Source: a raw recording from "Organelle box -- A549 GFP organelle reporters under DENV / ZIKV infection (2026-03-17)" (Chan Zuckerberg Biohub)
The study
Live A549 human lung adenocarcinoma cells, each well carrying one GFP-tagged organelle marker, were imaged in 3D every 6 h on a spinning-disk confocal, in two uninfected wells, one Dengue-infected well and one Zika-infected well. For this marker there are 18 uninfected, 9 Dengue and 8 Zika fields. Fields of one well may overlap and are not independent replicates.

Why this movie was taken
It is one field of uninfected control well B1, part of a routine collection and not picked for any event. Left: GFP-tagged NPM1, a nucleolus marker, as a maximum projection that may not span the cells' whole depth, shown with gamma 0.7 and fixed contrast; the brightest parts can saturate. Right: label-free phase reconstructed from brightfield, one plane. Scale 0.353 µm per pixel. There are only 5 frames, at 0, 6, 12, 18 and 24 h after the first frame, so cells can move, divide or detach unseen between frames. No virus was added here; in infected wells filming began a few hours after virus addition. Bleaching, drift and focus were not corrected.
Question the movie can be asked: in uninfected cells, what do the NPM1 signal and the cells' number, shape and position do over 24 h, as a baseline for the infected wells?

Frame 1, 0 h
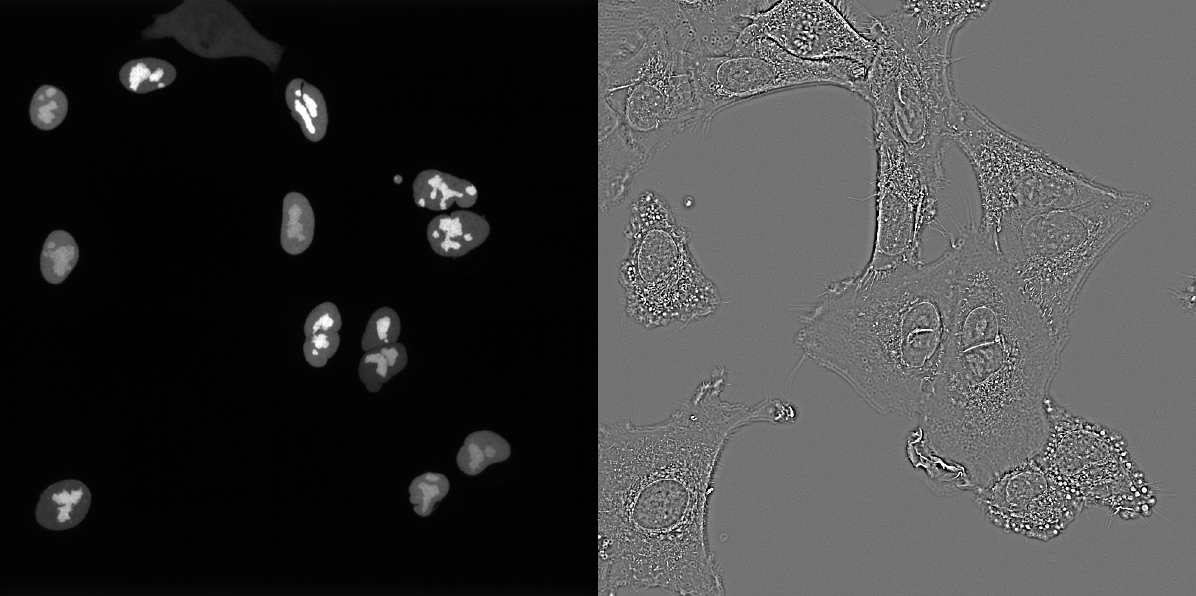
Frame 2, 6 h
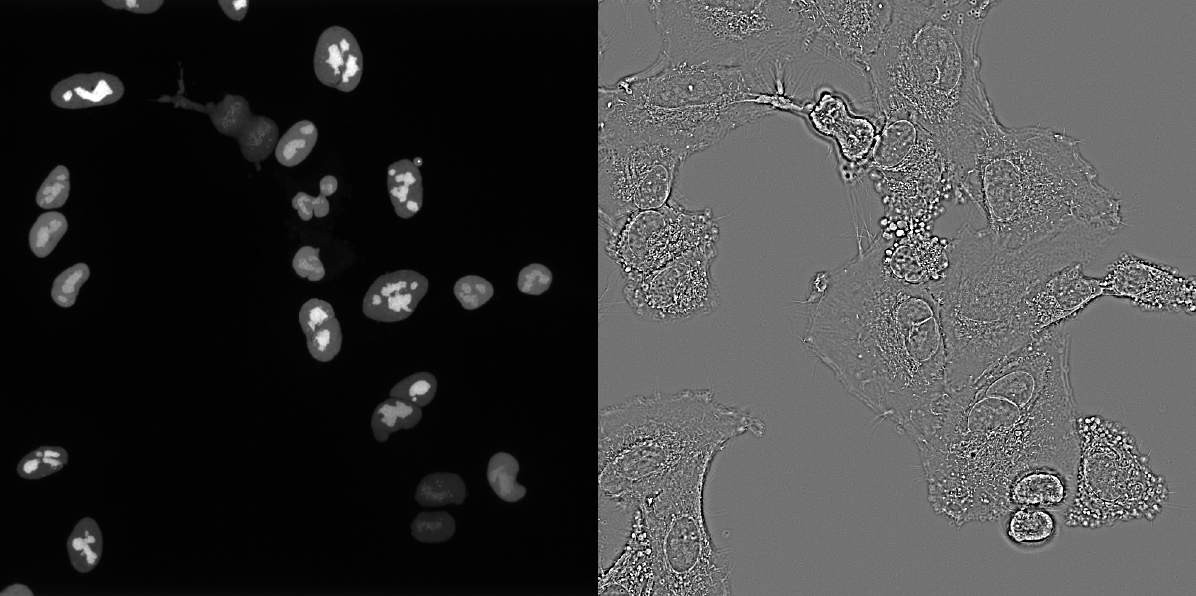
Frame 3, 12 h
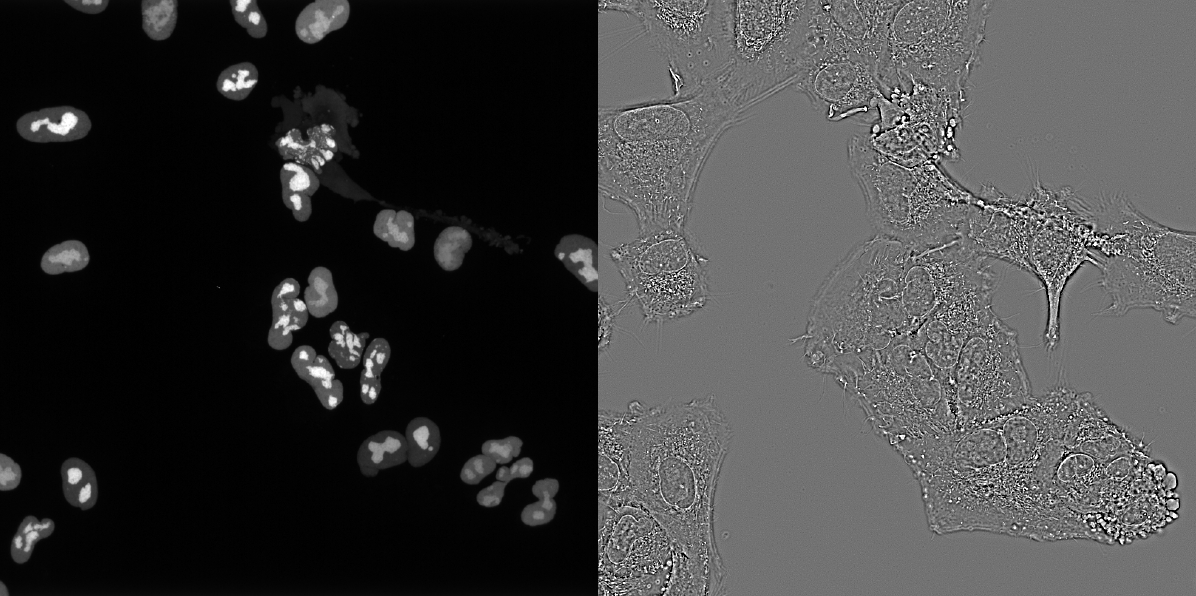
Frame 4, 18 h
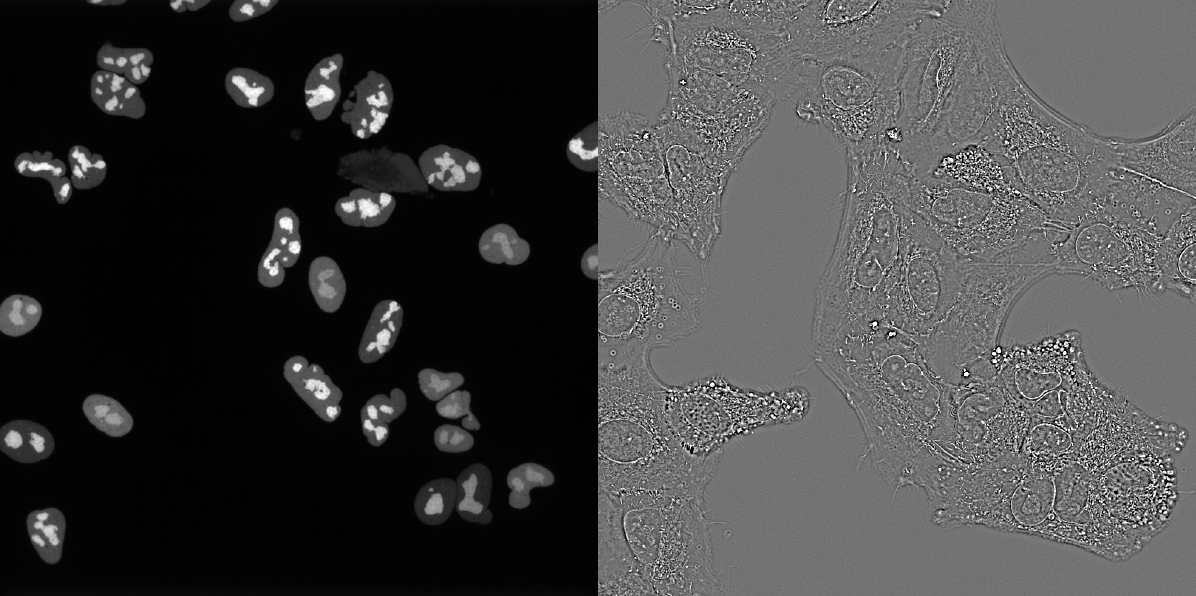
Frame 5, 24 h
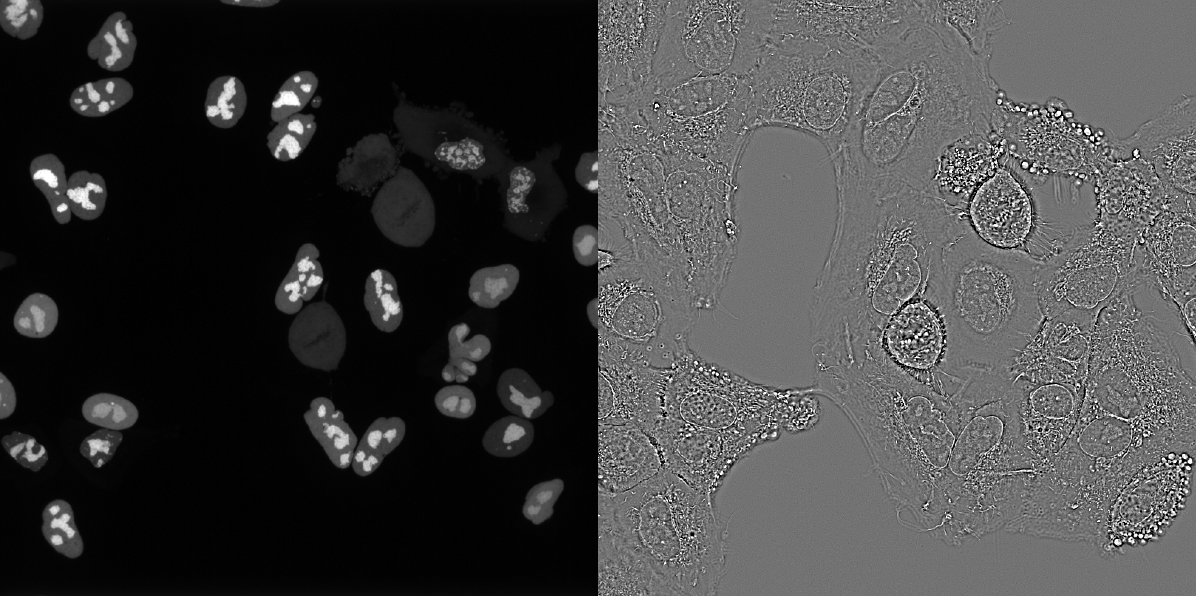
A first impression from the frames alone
A cell-like body holds diffuse NPM1 but shows no nucleus or nucleoli in two successive frames. Seen: at 18 and 24 h a granular body with a blebbed border contains dim, fairly even NPM1 with no nucleoli. Its middle is darker at 24 h, and no nucleus is outlined in phase. The metaphase cell touching it at 24 h has a smooth round outline and a chromosome bar, which this body lacks. Inference: it may be a cytoplast shed by an abnormal division, a dying cell, or a cell arrested in mitosis. A cytoplast is the most interesting reading, because NPM1 would have been stranded in cytoplasm with no nucleus to import it. If so, diffuse NPM1 in infected wells need not mean mitosis or viral redistribution. Identity between the frames is likely but not proven.

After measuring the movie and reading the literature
A cell fragment with no visible nucleus holds NPM1
In one of four uninfected movies checked, a cell-like body with no visible nucleus held a normally nucleolar protein spread through its cytoplasm in two pictures six hours apart; it may be a chromosome-free product of a faulty division, but no DNA stain was available to test that.

The main test is missing: no DNA, membrane or viability channel, and 6 h gaps. What follows concerns one body in one movie; 0 of 5 other movies (0 of 25 frames) showed a convincing counterpart.

NPM1 normally sits in nucleoli. In mitosis the nucleolus comes apart and NPM1 spreads (PMC4032110; mitotic cells here). Re-formed nuclei take it back. A cell part that never gets a nucleus should keep it dispersed.

The body is real. At 18 h it is tapered, granule-packed and about 374 um2; at 24 h it is rounder, blebbed and about 340 um2. In 2 of 2 frames phase outlines no nucleus, although neighbouring nuclei are plain, and NPM1 shows no nucleolus. 'Fairly even' needs correcting: a bright lobe or rim surrounds a zone at about half its level.

The bright parts (64 and 67) match three mitotic cells of the same movie (62-69) and exceed the one post-mitotic cytoplasm boxed (32). The whole-body mean (46 and 42) is lower than the metaphase cell's 64, and total projected signal fell 17% from 18 to 24 h. So diffuse NPM1 was still present, but retention without loss is not shown.

At 12 h a many-lobed nucleus lies beside two cytoplasms with a sharp step, about 28-31 against 43-59. This suggests a division in which one side took the chromatin. The division was not seen, and the 12 h rim is dimmer than the later lobe, which simple retention does not predict.

The dark zone is unresolved. Metaphase bars lower the signal only to 0.82-0.87, the body's zone to 0.43-0.53. It coincides with dense granules, and some nucleated cells show dim organelle areas beside the nucleus. But the control ratios scatter (0.72, 0.27), the granularity correlation is negative in mitotic cells too, and condensed, NPM1-poor chromatin would also look dark.

Could the processing have made it? A maximum projection cannot erase a bright nucleus inside its slab, but it may not span the cell, and phase is one plane. A nucleus missed by both is unlikely, since neighbours appear in both, yet not excluded. Projection makes intensity depend on shape, so total signal is not volume. Gamma was undone, saturation is below 0.1% and nuclei did not dim.

An anucleate fragment from a faulty division is the best reading, at about 0.55. A dying fragment (0.20), a delayed mitosis (0.10) and two different objects (0.10) remain. The record does not mention it; I found no report of NPM1 stranded in a cytoplast, within openly licensed titles, abstracts and passages. As a baseline, this movie shows that diffuse NPM1 without nucleoli can occur in an uninfected well outside an evident mitosis. The archive's z-stack and virtual nuclear stain could settle it.

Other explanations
1) Dying cell or apoptotic fragment, with NPM1 released from a lost or leaky nucleus (~0.20). For: blebbed edge, coarse granules, dark zone that could be condensed NPM1-poor chromatin, 17% signal fall. Against: spread and tapered at 18 h with a smooth lobe, no refractile collapse; the dying-looking ZIKV_8 body (n = 1) is a refractile ball of blebs. Blebs also edge a nucleated early post-mitotic cell at 24 h. A cytoplast may itself be dying.
2) Cell delayed in mitosis with chromosomes hidden (~0.10). For: level of the bright parts; flat mitotic cells occur (main 0 h, unA1_5 18 h). Against: those show a chromosome figure; the dark zone is larger and deeper than two metaphase bars; needs a long delay if it is one object.
3) Two different objects at 18 and 24 h (~0.10). For: cells move between frames and drift registration failed. Against: similar area, peak, dark-zone ratio and granularity, and no like body in five other movies. If true, the persistence claim falls.
4) Nucleus outside the projected slab and the phase plane, or another display effect (~0.05). Against: neighbouring nuclei appear in both channels at the same frames.

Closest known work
Nearest opened: PMC4032110 (passages), Ki-67 and the mitotic chromosome periphery. Same: nucleolar proteins including B23/NPM1 leave the disassembled nucleolus and join the perichromosomal layer in mitosis. Differs: no anucleate daughters. Left as new: a single candidate body in which diffuse NPM1 persists without a visible nucleus.
- PMC5797227 (passages), drug-induced monopolar cytokinesis: a possible route to one-sided chromosome inheritance. Differs: drug-treated; passages read do not mention anucleate products. Established knowledge, not checked in print here: such divisions can give chromosome-free cytoplasts.
- PMC12341899 (passages): enucleated Amoeba proteus survive and migrate. Differs: micromanipulated amoeba, no NPM1.
- PMC11312075 (passages): NPM1 review on shuttling, stress and mitotic phosphorylation; no cytoplast case in the passages.
- PMC3382600, PMC6721694, PMC4443816: asymmetric, multipolar or failed divisions; word searches for anucleate/cytoplast gave no match.
- PMC7575006 (abstract only): circovirus moves NPM1 to the cytoplasm; another virus, nucleated cells.

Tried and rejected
- Phase correlation for drift gave inconsistent shifts dominated by cell movement; not used for identity.
- Granularity-NPM1 correlation is negative in mitotic cells too; weak evidence.
- Dark-zone ratios in nucleated cells (0.72; 0.27, the latter in a very dim cell) use hand boxes and scatter widely; they do not secure the organelle reading.
- The claim that NPM1 was 'not lost' over 6 h is dropped: peak was stable, total fell 17%.
- The claim that post-mitotic clearance is import and not degradation is dropped: one body, no test.
- The detector over 6 movies gave 35 hits; it found the body and the mitotic cells (positive control), needed sorting by eye, and only 32 were shown as crops.
- Hidden nucleus in the smooth 18 h lobe: no outline in phase, level 64-70 against nuclear medians of 355-405.

